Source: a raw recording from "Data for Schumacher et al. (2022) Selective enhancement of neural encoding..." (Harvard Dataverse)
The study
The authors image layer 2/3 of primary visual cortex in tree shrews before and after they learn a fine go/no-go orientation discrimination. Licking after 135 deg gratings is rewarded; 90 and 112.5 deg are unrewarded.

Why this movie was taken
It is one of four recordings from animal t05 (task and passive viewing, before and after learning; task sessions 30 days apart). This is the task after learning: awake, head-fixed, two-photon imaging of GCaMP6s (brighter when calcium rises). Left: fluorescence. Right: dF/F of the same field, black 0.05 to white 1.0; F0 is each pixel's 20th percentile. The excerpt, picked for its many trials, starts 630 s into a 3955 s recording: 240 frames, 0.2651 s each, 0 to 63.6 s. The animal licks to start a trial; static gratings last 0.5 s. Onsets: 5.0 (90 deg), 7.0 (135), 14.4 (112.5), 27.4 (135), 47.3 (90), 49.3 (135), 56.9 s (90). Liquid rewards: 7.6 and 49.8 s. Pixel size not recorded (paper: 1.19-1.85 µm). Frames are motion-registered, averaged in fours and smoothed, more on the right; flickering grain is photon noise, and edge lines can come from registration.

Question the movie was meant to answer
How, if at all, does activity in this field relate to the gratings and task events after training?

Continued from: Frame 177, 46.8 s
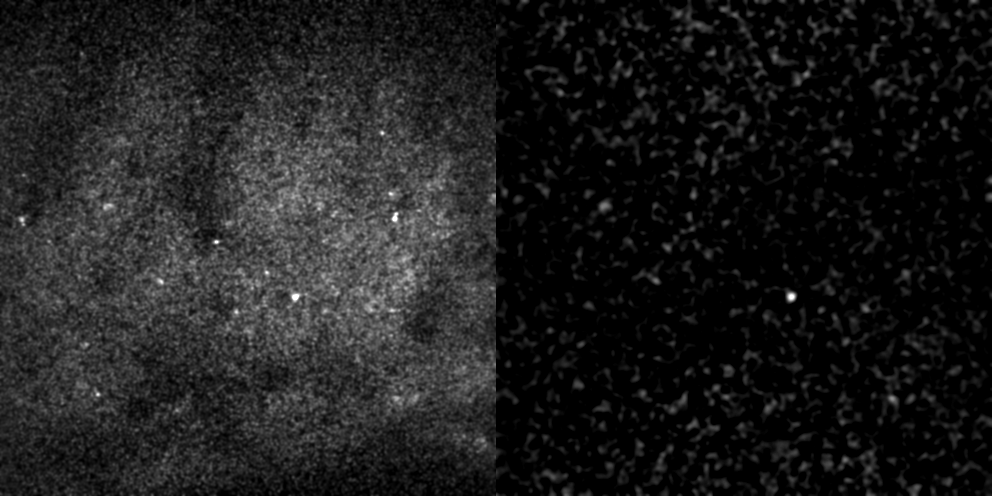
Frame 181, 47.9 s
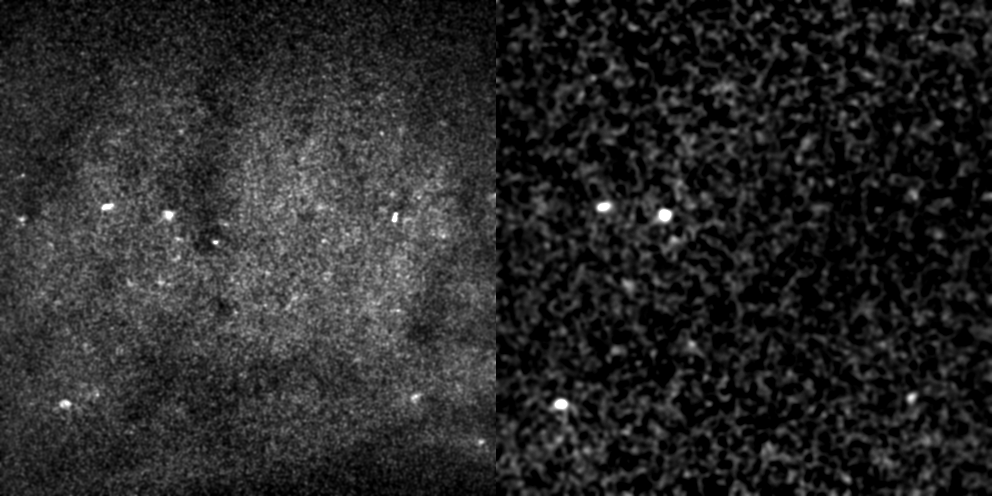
The second 90 deg grating drives a fast, sparse response in the same neurons as the first, from an almost quiet network. The neuron firing before the trial dims steadily from 46.8 s and is only a trace by 47.4 s, so its calcium was already clearing and barely contaminates this response.

At 47.4 s no cell has clearly responded, but by 47.6 s, 0.3 s after onset, two widely separated neurons have jumped to strong dF/F with matching raw brightness. They lie exactly where two of the three 90 deg responders did at 5.3 s, and the third of that trio rises weakly. dF/F haze also rises, probably from driven axons and dendrites. Same cells, same latency and no gradual build-up support orientation-tuned visual drive over anticipation.

Another neuron, near one of the two, stays weak until 47.6 s and is brilliant by 47.9 s, so it probably fired its main burst later, near grating offset; it also brightened after the first 90 deg responders at about 6 s. A distant cell emerges then too. No reward is involved; licking or arousal could still contribute.

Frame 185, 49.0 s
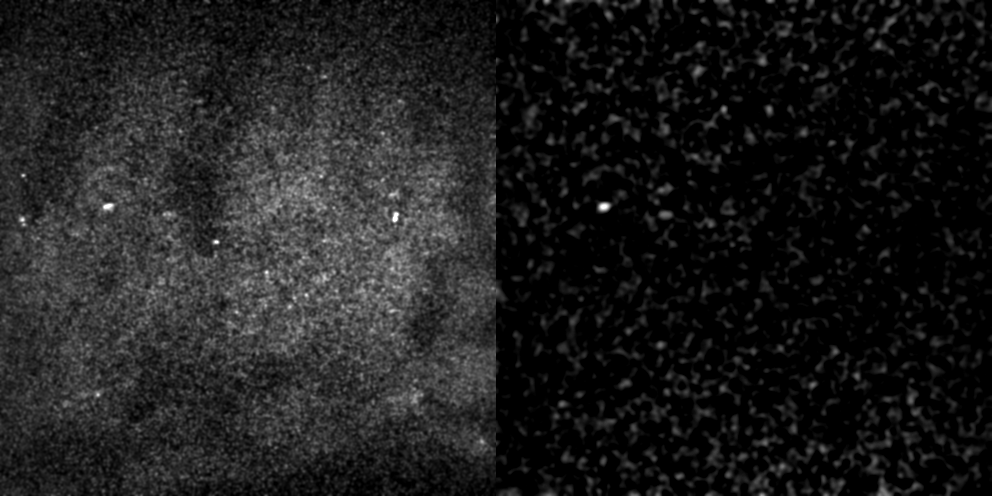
The 90 deg response runs down without recruiting further neurons, and the network nears the next trial almost silent. dF/F haze falls steadily across the field from 47.9 to 49.0 s, probably as driven axons and dendrites stop firing. The distant cell is brightest near 48.2 s and weak by 48.7 s. One of the neighbouring pair and the lower cell shrink smoothly to traces by 49.0 s, each losing half its signal within about 0.8 s, like most cells in this field, so calcium clearance after spiking stops is enough to explain it.

The pair's other cell dims far less and is still strong at 49.0 s, so it probably fired longer or entered the decay later, having peaked last. It must be discounted when judging the 135 deg grating 0.3 s away.

Unlike the 112.5 deg trial and the 135 deg trial at 27.4 s, no clear late sequence follows, and the far-side and lower neurons shared by those two sequences stay dark. However, the lower and far-side cells took 1.6 s or more to appear after 112.5 deg, so the next grating, two seconds after this one, may simply arrive too soon to tell.

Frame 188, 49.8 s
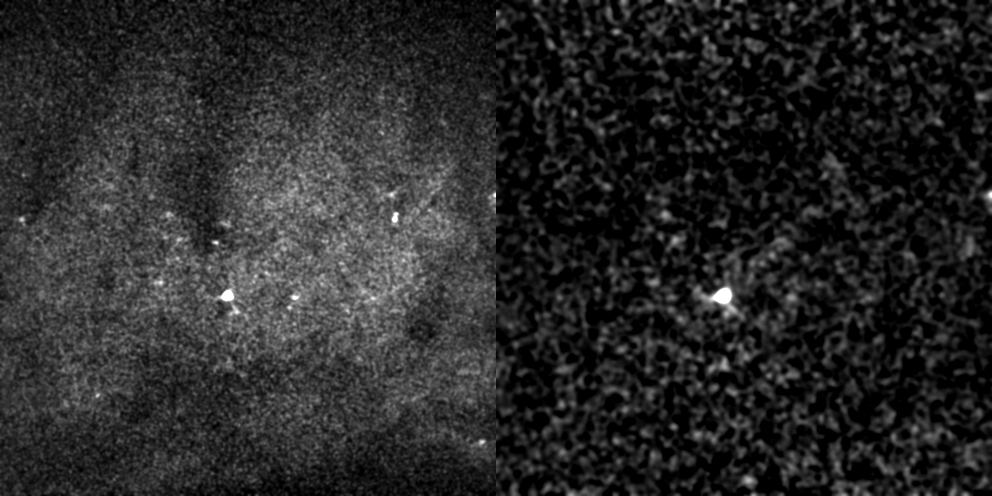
The third 135 deg grating drives the same lead neuron as the first two, very fast and from a nearly silent network. The neuron near the lower end of the vessel shadow is at most a trace at 49.2 s, yet its dF/F is at the top of the range by 49.5 s, about 0.2 s after onset. It has now reached the top of the range within about 0.3 s of all three 135 deg gratings, and stayed dark after both 90 deg gratings. This onset precedes the reward at 49.8 s, so reward cannot have started it; orientation-tuned visual drive fits best, though licking or arousal could add to it.

By 49.8 s the cell's signal has widened, with short extensions from its body in the pattern seen at 7.5 and 27.9 s. These are probably proximal dendrites filling with calcium as spikes spread back into them. dF/F haze also rises broadly, and another cell lights up at the field edge; with reward just arriving, late visual drive is likelier than a reward effect.

The remaining 90 deg cell is nearly gone by 49.5 s, so it barely contaminates this response.

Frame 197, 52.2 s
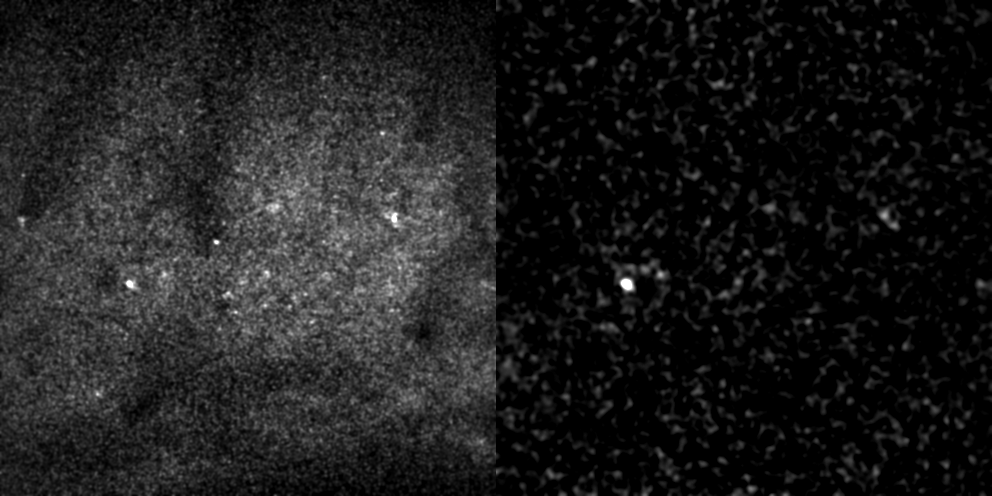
The 135 deg response passes from its first neuron to later ones, then narrows to a single strongly active cell. At 50.0 s the first neuron still fills brightly, while a cell across the vessel shadow, a weaker neighbour and two cells on the opposite side light up. By 50.6 s the cell across the shadow is brilliant and two more are strong on the far side, but most of these recruits fade within about a second.

The first neuron's dendritic signal has largely faded by 50.6 s while its body still looks full. The body is at the display ceiling, so this need not mean that dendrites clear calcium sooner. Its body then shrinks smoothly and is nearly gone by 52.2 s, as expected once spiking falls. The late cell, which also answered 112.5 deg and the first 90 deg grating, stays near the top of the range, so it probably kept firing, although saturation could hide some decay.

The recruits follow both grating offset and reward at 49.8 s, so either could contribute, as could licking. The lower and far-side neurons that fired together after the unrewarded 14.4 and 27.4 s gratings are not recruited strongly here, nor were they after the rewarded 7.0 s grating. Haze falls broadly as axons and dendrites quieten.

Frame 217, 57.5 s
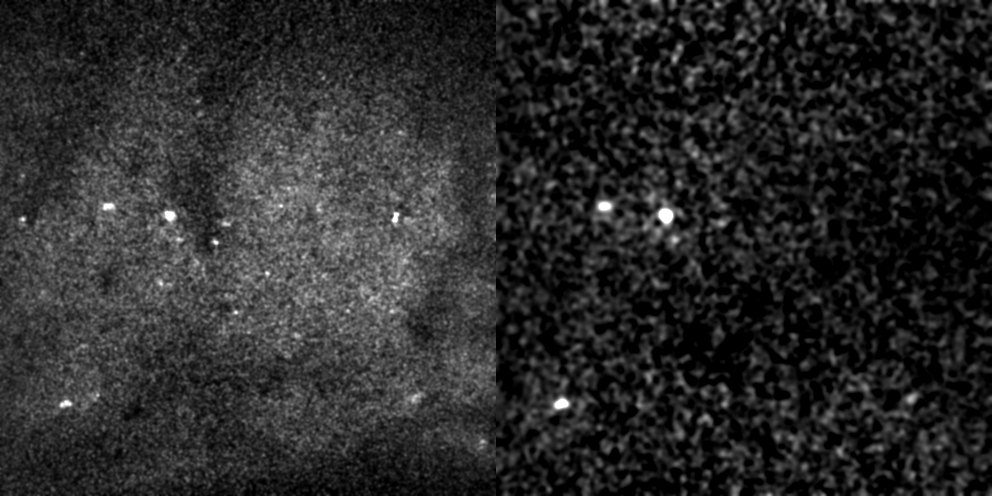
The late 135 deg activity ends and the network falls silent, then the third 90 deg grating recruits the 90 deg neurons again. At 53.0 s the persistent cell is dimming while a neuron nearer the vessel shadow brightens, with weaker signals elsewhere and raised haze. This firing comes over three seconds after grating onset and reward, so neither is a direct trigger. Both cells are down to weak signals by 54.0 s, a fall within the usual range for cells in this field, so calcium clearance is enough to explain it.

No cell stands out from 54.8 to 55.6 s, and only one faint spot appears at 56.7 s, just before onset. Trial-starting licks or anticipation therefore need not activate visible cells here.

By 57.5 s, 0.6 s after onset, three neurons are strongly active in both signals, one with a faint neighbour, and haze rises. All three lie exactly where the strong cells of the 47.3 s trial did, and two of them also led the first 90 deg response, so they have now fired early to all three 90 deg gratings. The 135 deg lead neuron stays near baseline. Repeatable, orientation-tuned visual drive fits best. None matches the two bright cells of 53.0 s.

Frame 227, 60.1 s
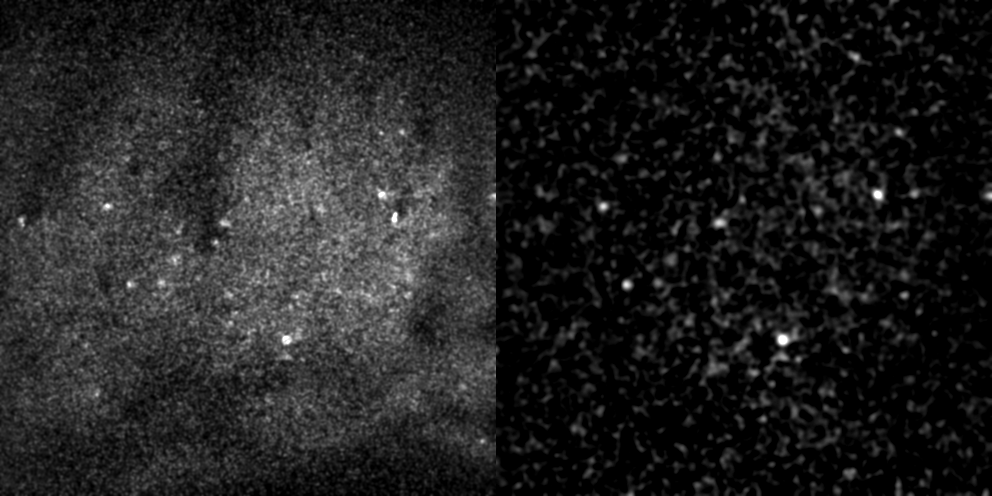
Activity passes from the first 90 deg responders to a different, more widely spread set of neurons, with no grating on the screen and no reward. The two nearby early cells hold through about 58.3 s, then fade to roughly half by 58.8 s and further by 59.1 s, while the lower one is already dimming at 58.3 s. This smooth fall fits calcium clearance after spiking drops.

The recruits arrive in turn. A neuron below the early pair, one of the first trial's 90 deg cells, appears by 58.0 s, and by 58.8 s three more are active: one beside the vessel shadow, one lower, and one far across the field that strengthens to 59.3 s. The lower and far-side cells are the two that fired together after the 112.5 deg grating and the 27.4 s 135 deg grating. By 60.1 s the first recruit and the vessel-side cell have faded, while the lower cell stays near the top of the range, so it probably kept firing.

These two neurons have now fired late after all three gratings that ended a sequence without reward, and not after either rewarded 135 deg grating. An outcome or state signal, or recurrent excitation, could recruit them; licking or eye movement remains possible. The 47.3 s trial ended too soon for a fair comparison, because this pair appears here only about 1.7 s after onset.

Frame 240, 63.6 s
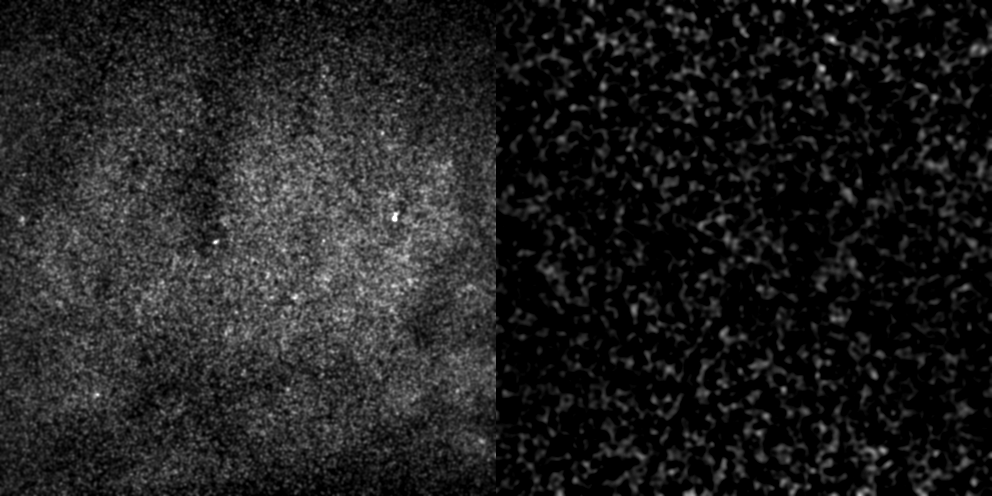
The late activity after the 90 deg grating ends with one last handover, and the network returns to near silence. At 60.7 s two neighbouring neurons light up in both signals, almost four seconds after grating onset, while the lower cell and one across the field stay strong and most others fade. By 61.2 s all have faded to weak signals and by 61.7 s they are gone, so spiking probably stopped; the tissue texture is steady, so focus movement is not needed to explain it. One small cell fires at 62.5 to 62.8 s, with a faint signal across the field lasting to 63.1 s; no bright cell stands out at 63.6 s.

Across the excerpt, gratings most consistently recruit sparse neurons within about 0.2 to 0.6 s, and the same cells return: one neuron led all three 135 deg responses, and two led all three 90 deg responses, one of them also answering 112.5 deg. Later firing also reuses cells. A lower and a far-side neuron fire together after the three sequences that ended without reward and not after the two rewarded ones, while a trio beside them fires spontaneously. With a single 112.5 deg trial and no lick times, full tuning, choice and learning effects remain unresolved.

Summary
Layer 2/3 neurons receive visual drive through layer 4 and from one another, and local inhibition keeps firing sparse. GCaMP6s reports spike-driven calcium entry and decays slowly. The field is near silent at 0.0 s. The first 90 deg grating (5.0 s) recruits three clear cells by 5.3 s; 135 deg (7.0 s) recruits a different lead neuron by 7.2 s, before reward. The 112.5 deg grating (14.4 s) drives two of the 90 deg cells by 14.9 s, then a relay of other neurons and a compact burst at 20.2 s. A pair fires about a second before the 135 deg trial at 27.4 s; the earlier 135 deg lead neuron responds again by 27.7 s, with late activity still present at 30.9 s. Sparse spontaneous bouts follow, repeating a trio of cells (33.5, 36.2 and 40.2 s). The 90 deg (47.3 s) and rewarded 135 deg (49.3 s) gratings recruit their own earlier cells within 0.2 to 0.3 s. The last 90 deg grating (56.9 s) does so again, followed by late handovers before near silence at 63.6 s. Haze rises with every grating, probably in axons and dendrites.

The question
Activity relates most clearly to which grating appears. One neuron reaches the top of the dF/F range within about 0.3 s of all three 135 deg gratings and after none of the three 90 deg ones; two others do the reverse. Across the recorded cells, early responses to the same grating resemble each other (mean correlation about 0.6) while those to 90 and 135 deg do not (about -0.2). The single 112.5 deg response looks more like 90 deg. The separation is not total: the neuron left from the 90 deg response at 49.0 s is also active late in the 135 deg trial at 30.9 s. The lead 135 deg response begins before reward at 7.2 and 49.5 s and occurs without reward at 27.7 s, so it does not need reward. In the pre-training excerpt the same field is recognisable, and neurons at the matching places already prefer 135 or 90 deg, so this preference was not created by training. Late firing is less tied to the grating, and spontaneous bouts at 33.5 and 40.2 s also occur. Few trials and unknown lick times leave full tuning, choice and the size of any learning effect unresolved.

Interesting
1. A lower and a far-side neuron fire together only three times: 16 to 19, 28 to 30 and 58.6 to 61 s, after the three sequences that ended without reward, whatever the orientation, and not after the two rewarded ones. This could be an outcome signal, but before training neurons at the matching places fired within about a second of rewarded 135 deg gratings, so absence of reward is not a general rule. The co-firing is nearly certain; its cause is a guess. Many trials sorted by outcome, licks, eye position and pupil would test it.

2. A trio spread across the field fires together at 11.4, 33.5, 36.2 and 40.2 s, mostly far from any grating, and another pair fires before the 27.4 and 47.3 s trials. In mouse visual cortex, spontaneous layer 2/3 ensembles are also active in evoked activity and some last for weeks [PMC8376248]. The recurrence is fairly sure. Long recordings in darkness with lick tracking would separate spontaneous ensembles from trial preparation.

3. The neuron at the place of the 135 deg lead cell also answered 112.5 deg near the top of the range before training, but only weakly at 14.9 s here. Training could sharpen its rejection of the unrewarded neighbour, but this is one trial each and confidence is low; its response to 112.5 deg over all trials of both sessions would test it.

4. Extensions around this neuron brighten in the same pattern on all three 135 deg trials, probably its proximal dendrites. Because the body saturates the display, their earlier fading does not show faster clearance. Fast, unsaturated imaging of sparsely labelled cells would test that.

